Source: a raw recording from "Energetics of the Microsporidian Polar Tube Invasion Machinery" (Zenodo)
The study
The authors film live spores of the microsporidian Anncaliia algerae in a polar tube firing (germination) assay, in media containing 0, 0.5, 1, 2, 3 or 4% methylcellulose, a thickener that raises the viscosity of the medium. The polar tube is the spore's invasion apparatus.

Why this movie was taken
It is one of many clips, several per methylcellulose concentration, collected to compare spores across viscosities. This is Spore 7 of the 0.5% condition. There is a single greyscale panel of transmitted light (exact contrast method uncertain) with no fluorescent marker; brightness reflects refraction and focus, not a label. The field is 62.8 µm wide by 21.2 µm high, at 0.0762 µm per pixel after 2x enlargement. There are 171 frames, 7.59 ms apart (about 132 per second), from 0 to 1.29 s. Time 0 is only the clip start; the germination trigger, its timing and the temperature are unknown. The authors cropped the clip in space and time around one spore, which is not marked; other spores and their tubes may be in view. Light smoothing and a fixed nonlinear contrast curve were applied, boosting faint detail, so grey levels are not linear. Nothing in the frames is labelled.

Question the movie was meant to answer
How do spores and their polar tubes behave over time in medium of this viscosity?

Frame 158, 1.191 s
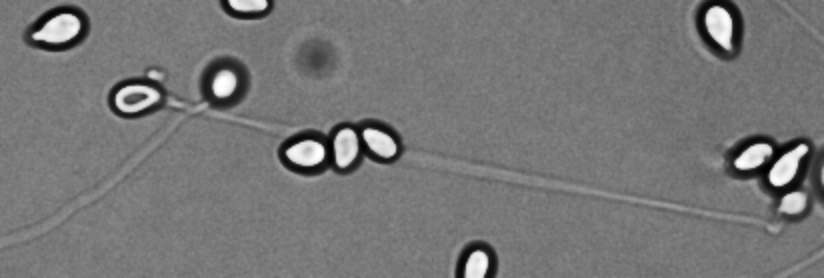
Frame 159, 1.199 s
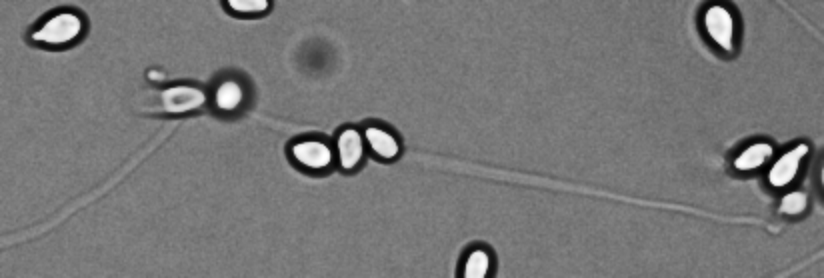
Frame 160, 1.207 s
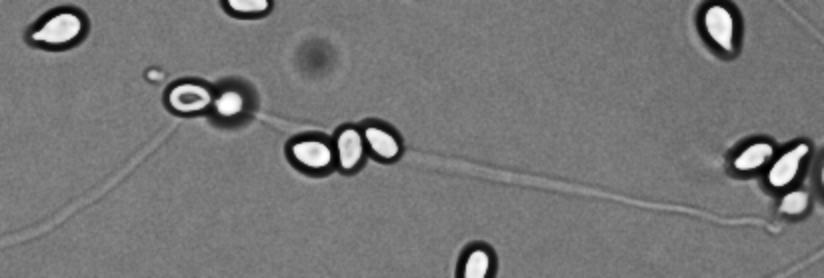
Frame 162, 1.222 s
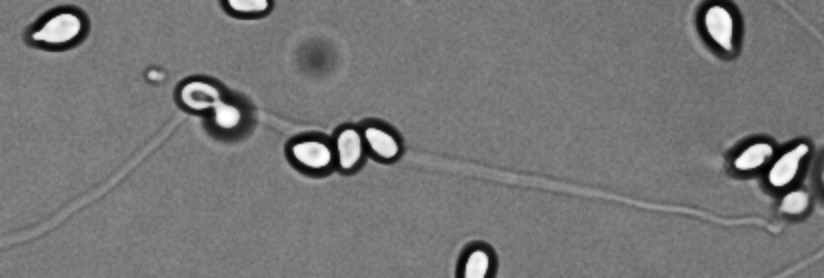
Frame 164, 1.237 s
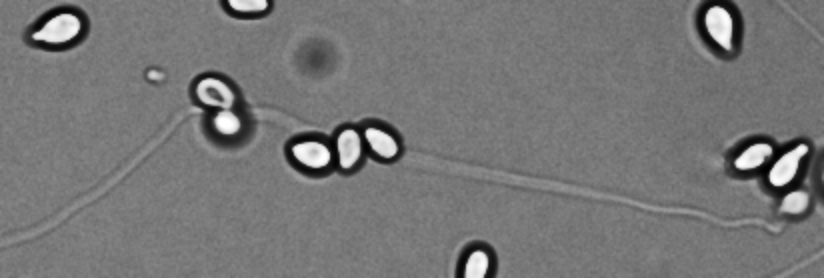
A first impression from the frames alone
The fired spore creeps along its shortening tube, then snaps about 3.5 µm in one frame. After the probable cargo appears, the spore is hauled toward its tube at about 18 µm/s and slows. It then jumps about 3.5 µm within 7.6 ms (1.191 to 1.199 s), with trailing streaks that vanish in the next frame. Isolated spores and the debris speck do not move, so this is not flow. Inertia is negligible at this scale, so the jump needs stored elastic energy and a restraint that failed, such as a glass adhesion or a snag at the crossing. The emptied tube would then act as a loaded spring. Elastic recoil of this kind is not part of the background.

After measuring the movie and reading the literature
Emptied infection tube yanks its spore forward
In one movie, after a microsporidian spore delivers its contents through its long tube, the tube pulls straight and drags the empty spore forward, first slowly and then in a single 3.6-micrometre jump, as if a restraint under tension had given way.

The jump is real, in one spore of six movies. The fired spore moves toward its tube at about 20 µm/s, nearly stops for four frames, then covers 3.64 µm in one 7.59 ms interval. Isolated spores, a defocused disc and a debris speck beside its path stay put, so this is neither flow nor a stage jump.

The surrounding events point to tension. As the cargo bead swells, the wavy tube is drawn straight, and the spore moves in the same frames. During the stall the neighbour whose tube crosses this one is dragged. In the jump frame the neighbour and the clustered spores on the tube shift together, by 0.14 to 0.94 µm, and the far tube becomes wavy again.

Where the tension was stored is not shown. The traced contour falls from 48.2 µm taut to 44.4 µm, but this is not evidence for even stretch: about 3.6 µm of path is hidden behind the neighbour, and bends in the far tube come back almost where they were. The loss lies near the spore, or in hidden slack. In the control-medium clip, where the whole tube is visible, the middle of the tube also stays in place while the free part beside the spore shortens by about a third. Elastic shortening there and re-entry of tube into the spore would look alike. Tilt could exaggerate the figure.

Hauling repeats: the spore moves toward its tube after cargo exit in three of three other clips with visible cargo, and in none of two clips without it. The large jump repeats in none of five; spore 8 shows one 0.57 µm slip. Six clips are few, and no clip changes adhesion. The authors dried spores onto the coverslip, so a failing bond to glass is the likeliest restraint, but a snag at the crossing remains nearly as plausible.

Shortening after cargo release is published: 3% in A. algerae and 24% in E. hellem, with flattening waves, and wall contraction has been likened to recoil. Keyword reading of the source paper found nothing on hauled spores. What is left is the hauling, the stick-and-release and the concentration of loss near the spore. The older A. algerae study cited for shortening was not opened. This is a mechanical consequence of known shortening, worth following because a restrained spore might report how much force the emptied tube bears.

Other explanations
Flow, stage jump, dropped frames: about 1%; controls still.
Thrust from the spore: about 3%; outflow at the tube end would push it the other way.
Active or steady shortening without stored tension: about 5% for the jump, plausible for the creep; it does not explain a stall then 480 µm/s.
The neighbour's tension alone pulls the fired spore: about 6%. For: neighbour and spore move together and stay in contact. Against: spores 8, 12 and 3 are hauled without such a hooked neighbour.
Tube drawn back into the spore rather than shortened: cannot be excluded (see above). For: in spore 12 the middle of the tube stays in place (bends near x 420 and 510) while the free part next to the spore shortens from about 11.7 to 8.0 µm, about 32% (read off); the main movie loses a similar share near the spore. Against: none decisive.
Tube breaking: about 1%.
Projection: tilt of the out-of-focus proximal tube could exaggerate the shortening, but not create the in-plane jump.

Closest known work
Nearest: PMC7526891 (opened by keyword). A. algerae tubes shorten 3%, E. hellem 24%, measured 3 s after sporoplasm ejection; waves flatten as cargo emerges; E. hellem shortening is described as spread along the tube rather than retraction into the spore coat. Same: shortening and straightening after cargo exit. Left as new: hauling of the spore, the stall and jump, and loss concentrated near the spore in two A. algerae clips.
PMC10931468 (opened by keyword): V. necatrix tube shortens after cargo emerges; protein layer stretches and contracts, likened to mechanical recoil; no hauled spore in the passages read.
PMC10468886, PMC10381864 (reviews, opened by keyword): rapid shortening and elasticity cited.
Reference 24 of PMC7526891, said to report similar shortening in A. algerae, was not opened and may describe hauling.

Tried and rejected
An earlier reading, that the whole tube was stretched evenly by about 8%, is withdrawn: far bends return almost in place and part of the path is hidden. Flow, stage jump and duplicate frames rejected. Apparent 1 µm debris motion in a check was the spore entering the box. The nearest-blob tracker failed for spores 8 and 12 and was replaced. The contour jitter SD of 0.2-0.3 µm covers point placement only, not hidden or out-of-plane path. Spore 3 distance is approximate: its two spores drift at different rates.

